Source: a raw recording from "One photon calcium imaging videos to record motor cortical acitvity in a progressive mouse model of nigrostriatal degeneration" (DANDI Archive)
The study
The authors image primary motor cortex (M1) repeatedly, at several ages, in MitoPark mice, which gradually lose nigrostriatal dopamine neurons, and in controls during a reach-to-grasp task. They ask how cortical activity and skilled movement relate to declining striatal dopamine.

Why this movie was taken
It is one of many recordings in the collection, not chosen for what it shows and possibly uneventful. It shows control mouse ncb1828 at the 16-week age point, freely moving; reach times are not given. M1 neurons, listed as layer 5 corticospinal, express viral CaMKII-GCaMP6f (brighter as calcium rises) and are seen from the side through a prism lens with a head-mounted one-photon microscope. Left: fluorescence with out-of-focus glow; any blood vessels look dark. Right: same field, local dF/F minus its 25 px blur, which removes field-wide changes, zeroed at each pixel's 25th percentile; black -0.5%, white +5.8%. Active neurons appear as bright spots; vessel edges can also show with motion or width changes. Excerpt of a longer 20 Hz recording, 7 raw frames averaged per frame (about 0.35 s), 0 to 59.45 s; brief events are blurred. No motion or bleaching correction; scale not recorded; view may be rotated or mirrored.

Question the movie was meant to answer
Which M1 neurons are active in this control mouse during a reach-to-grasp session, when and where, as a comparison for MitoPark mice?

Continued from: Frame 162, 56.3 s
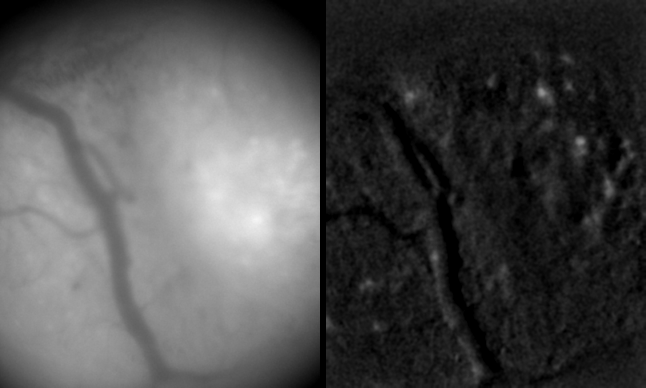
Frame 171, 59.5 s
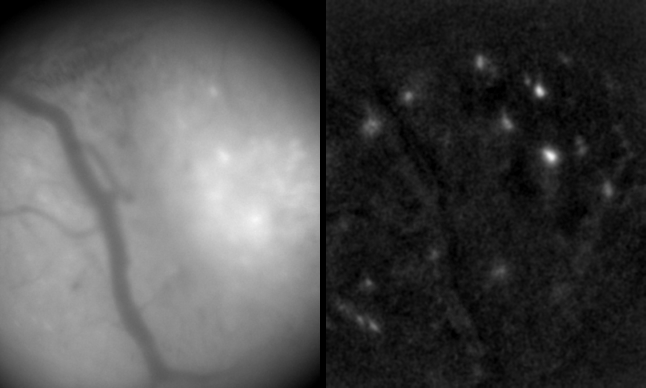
M1 re-engages the upper band and then hands the lead to a neuron in the dense region. The upper-band cell that stood out at 56.3 s climbs to a peak around 57.4 to 58.1 s, as a cell nearer the upper tissue and a tapered neighbour join, then dims. It sits where the pyramidal neuron of 22 to 28 s did, so it is probably the same cell firing again. The dense-region neuron stands out by 58.1 s and is the brightest by 59.5 s, clear in the raw view; it matches the deeper-lying neuron active between about 4 and 15 s. The glow beneath it weakens as it climbs, so that glow is probably a separate out-of-focus cell or neuropil. M1 is therefore re-using neurons after pauses of tens of seconds.

These neurons gain calcium while vessel contrast and mottling fade, which favours spiking. The cell beside the upper vessel peaks near 57.7 s and outlasts the mottling, whereas most dense-region streaks vanish. Across the vessel, a blurred cell builds from 58.1 s and a short row of spots emerges by 59.5 s, perhaps several cells or a process.

The vessel and its branches recover much of their contrast as the tissue slides part of the way back, so displacement remains the likelier cause; a small change in blood volume cannot be excluded, because the main vessel still looks about 2% wider at the end.

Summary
Excitatory M1 neurons admit calcium when they spike. GCaMP6f reports that calcium, so each bright spot marks recent firing, smoothed here to about 0.35 s. Throughout this minute, activity stayed sparse and the active set kept changing: typically about seven cells stood more than 1% above baseline at once, with nearly none at 46.2 s. A tapered pyramidal neuron dominated from about 9 s to 17.5 s, with calcium peaks near 10.1, 11.5 and 14.0 s and signal in a probable apical dendrite, and wound down by 20.3 s. A row of neurons across the large vessel brightened together near 23.8 and 29.7 s. An upper-band cluster built up by 28.7 s, re-formed with new leaders by 32.5 s and was nearly silent by 37.4 s. Smaller sets followed, including a pair across the vessel at 38.8 to 39.5 s, the larger of which fired again at 42.3 s. The upper band returned from 47.2 s, and a dense-region neuron active early on led again at 59.5 s. Most of these changes remain when the tissue shifts are allowed for, which favours spiking, but some faint spots stay uncertain.

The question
Partly. The movie shows which M1 neurons were active, when and where: the tapered neuron (17.5 s), the upper-band cluster and dense-region cells (28.7 s), a small group across the vessel and the rounder dense-region cell (38.1 s), and a dispersed set (59.5 s). It does not show what they were doing for behaviour. Reach times are not given, so no cell can be tied to reaching, grasping, posture or rest. Corticospinal identity comes from the listing, not these images. One control minute, without motion correction or a time-matched MitoPark recording, illustrates normal activity but cannot support a comparison or test dopamine's role.

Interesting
1. The tapered neuron stayed bright for over ten seconds in three successive peaks, then took about four seconds to halve, while its close partner faded by 12.2 s. Many briefer signals here halve in about one second. This could mean repeated bursts tied to posture or a held state. I am fairly sure of the long signal and the peaks, less so of the firing pattern, since calcium load could prolong it. Unaveraged traces, spike inference and synchronised video would test this.

2. Much the same row of neurons across the vessel brightened together twice, about six seconds apart; the cells active there at 26.6 s were different ones. The row's signals rise and fall together far more than chance timing would give. They may share input linked to movement, because the tissue shifted both times, yet equally large shifts near 35 and 39.5 s came without them. Confidence is high for the grouping and low for the cause. Reach alignment and longer recordings would test it.

3. The main vessel and its branches darkened abruptly at 56.0 s, when the tissue jumped sideways and the main vessel looked about 5% wider. Both changes then eased together. Displacement probably explains most of this; confidence is moderate, and a small blood-volume change is possible. A calcium-insensitive reference signal and accelerometer data could separate these.

